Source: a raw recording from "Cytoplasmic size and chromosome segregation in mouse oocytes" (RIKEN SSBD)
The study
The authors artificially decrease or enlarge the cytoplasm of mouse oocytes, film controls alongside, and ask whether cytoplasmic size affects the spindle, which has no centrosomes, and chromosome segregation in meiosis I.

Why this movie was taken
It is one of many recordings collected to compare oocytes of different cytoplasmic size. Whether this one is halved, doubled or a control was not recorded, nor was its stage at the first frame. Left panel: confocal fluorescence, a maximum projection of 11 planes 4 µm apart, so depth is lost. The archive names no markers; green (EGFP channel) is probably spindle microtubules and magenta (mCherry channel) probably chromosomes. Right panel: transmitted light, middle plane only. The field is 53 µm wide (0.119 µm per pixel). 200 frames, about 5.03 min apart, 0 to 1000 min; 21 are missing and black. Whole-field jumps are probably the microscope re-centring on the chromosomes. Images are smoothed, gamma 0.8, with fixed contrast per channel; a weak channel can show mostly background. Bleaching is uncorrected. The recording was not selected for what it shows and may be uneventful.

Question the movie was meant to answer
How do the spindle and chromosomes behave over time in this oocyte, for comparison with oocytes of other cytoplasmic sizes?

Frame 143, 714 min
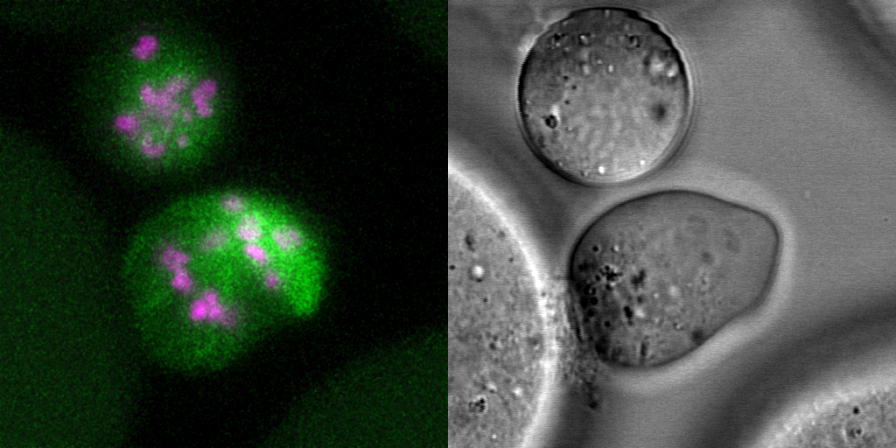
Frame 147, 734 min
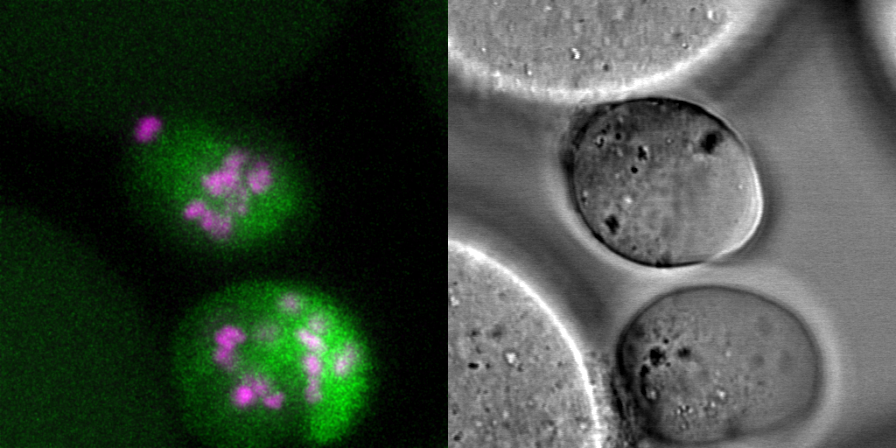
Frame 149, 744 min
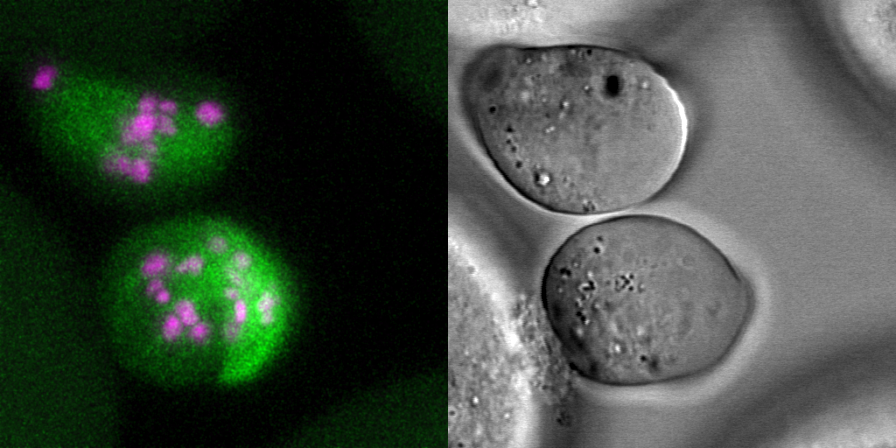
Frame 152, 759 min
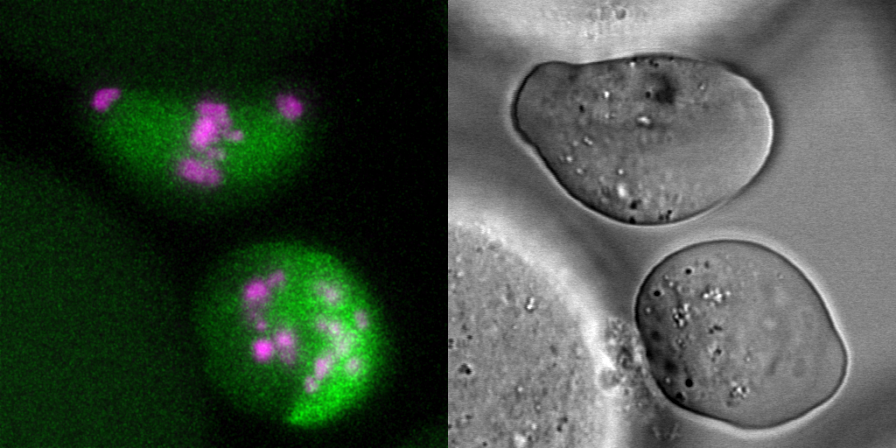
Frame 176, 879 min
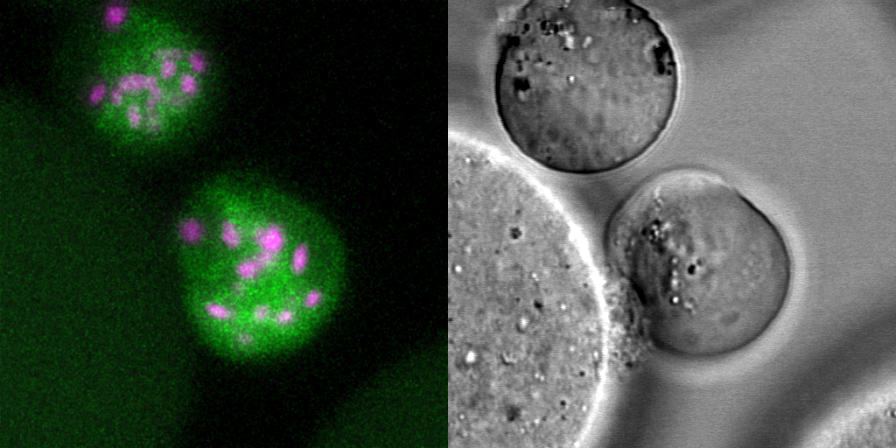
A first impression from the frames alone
One chromosome is stranded near each spindle end, and the same layout returns over about 6 h. Seen: single bodies near both ends flank an unsplit band at 643 min, 744-819 min and 955-1000 min, often about 12 µm from it. Established: dyads need attachment to both poles to align. Inference: these may be one-sided attachments held at the poles. A less ordinary option is one dyad whose sister chromatids parted early, one to each pole. The near-symmetry and persistence make this more than random misalignment.

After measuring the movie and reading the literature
Stray chromosome clumps flank a small cell's spindle
In one small cell that is probably a polar body, a stray chromosome body lay beyond each side of an undivided chromosome band in 31 of 62 readable images, and one of these strays was followed for nearly five hours.

What cannot be tested comes first. This movie has no kinetochore or checkpoint marker and depth is lost, so whether the strays are attached to the poles is unknown. Only one cell shows the layout, 1 of 5 small cells followed in four movies, and the other movies were viewed in sampled frames.

The cell is small, roughly 20-25 µm across by eye, and comes into view after the field leaves the original oocyte. It is probably an extruded first polar body, by inference. A body lies separate from an unsplit chromosome band on each side in 31 of 62 readable frames from 128 to 200. The layout is symmetric at 129-130 and in 9 of 9 frames at the end (10.8 µm each side), but unequal in 16 of 16 frames between 149 and 167 (12.5 and 8.8 µm). Strays lie at or just outside the green edge.

'Returns' is not the right word for one of them: it is found in 49 of 50 readable frames from 709 to 1000 min. The other overlaps the band at about 860-880 min and a body then emerges on the other side. Turning of the cell would explain this, and granules shift at the same time, but identity is unproven.

'One chromosome' is doubtful. The later strays are about twice as bright as the early ones (medians 193 and 204 against 93). Dividing the cell's total by an assumed 20 dyads makes the late strays about two dyads. Comparison with resolved bodies in the same cell makes them only 1.1-1.6 bodies, though those bodies are partly merged. Two dyads is therefore likely, not shown. Single chromatids parted to opposite poles are disfavoured for the late strays and less firmly for the early ones.

Projection could produce part of this. A stray above or below the spindle can look polar, overlap hides strays in the band, and planes 4 µm apart make brightness depend on focus. It is unlikely to produce a stray 7-14 µm from the band in 49 of 50 frames while the view of the spindle changes. The tiled frames and fixed contrast do not explain it.

The best explanation is failed congression, with attachment untested. The nearest paper opened, PMC6680117, reports chromosomes up to 15 µm from the centre in mouse prometaphase II and syntelic ones near the poles, with congression in about 70 min. What is left is one probable polar body where this lasts for hours. The source's full text was not available. Interest is low.

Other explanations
Exclusive alternatives for the strays' state, with the 0.45 above:

1. Unattached, outside the spindle at the cell edge: 0.35. For: dim green, concave corner. Against: one stray stays beyond the band in 49 of 50 frames and both are equidistant in 9 of 9 frames at the end. Position cannot separate this from one-sided attachment.

2. One dyad with sister chromatids parted to opposite poles: 0.07. For: two-sided, similar brightness. Against: the late strays, near 200, are 1.5-2 bodies, where a chromatid should be about half. Early readings of 74-80, in blurred frames, are nearer 0.6-0.9 of a dyad, so this is disfavoured but not excluded for 128-131.

3. Early or abortive anaphase: 0.03. Against: band unsplit to frame 200.

4. Other, including chromatin damage or clumping in a degenerating polar body: 0.10. Three other small cells collapse or clump.

Separate questions. Late strays as one dyad in better focus or more exposed: about 0.3. For: yardstick 2. Against: all late readings are 124 or more and early ones 132 or less. Second stray in 177-200 a different body from that in 149-170: about 0.3.

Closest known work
Nearest: PMC6680117 (opened at passages), 3D tracking in mouse meiosis II oocytes. Same: in prometaphase II some chromosomes move up to 15 µm from the centre, about the pole distance; in fixed cells syntelic chromosomes lie near the poles. Differs: secondary oocytes, congression done in 70 ± 20 min, and the first polar body only called 'deteriorating'. Left as new: one small cell with strays on both sides for hours, cause unknown.

PMC9101661 (opened at passages): review of polar chromosomes, mostly mitosis. Same: chromosomes near or behind poles align late and are prone to syntelic errors. Differs: mostly centrosomal cells.

PMC7253481 (opened at passages): paper with Kitajima and Kyogoku as authors, using EGFP-Map4 and H2B-mCherry, which supports the marker guess. No polar-body analysis in the passages read.

PMC2765619 and PMC8013787 (not opened; search openings only): background.

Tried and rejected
Aperture flux of isolated bodies was noisy because its background ring catches neighbours; it gave 65-78 for three early strays and 34 for a blurred one, against roughly 50-110 for many single bodies, and its late readings were cut off in the output. Watershed bodies merge touching chromosomes, so they overstate one dyad; reported as yardstick 2. The cell total depends on overlap and focus: with strays included it is about 1,900 at frame 160 but about 1,400-1,700 in 190-200, so bleaching or overlap is not constant. The first plate threshold failed in 191-200 and was rerun. Granule tracking was not attempted (single plane). Pole position from green profiles is rough because neighbouring green enters the strip. No new measurement was made for this revision; counts were retaken from checks.

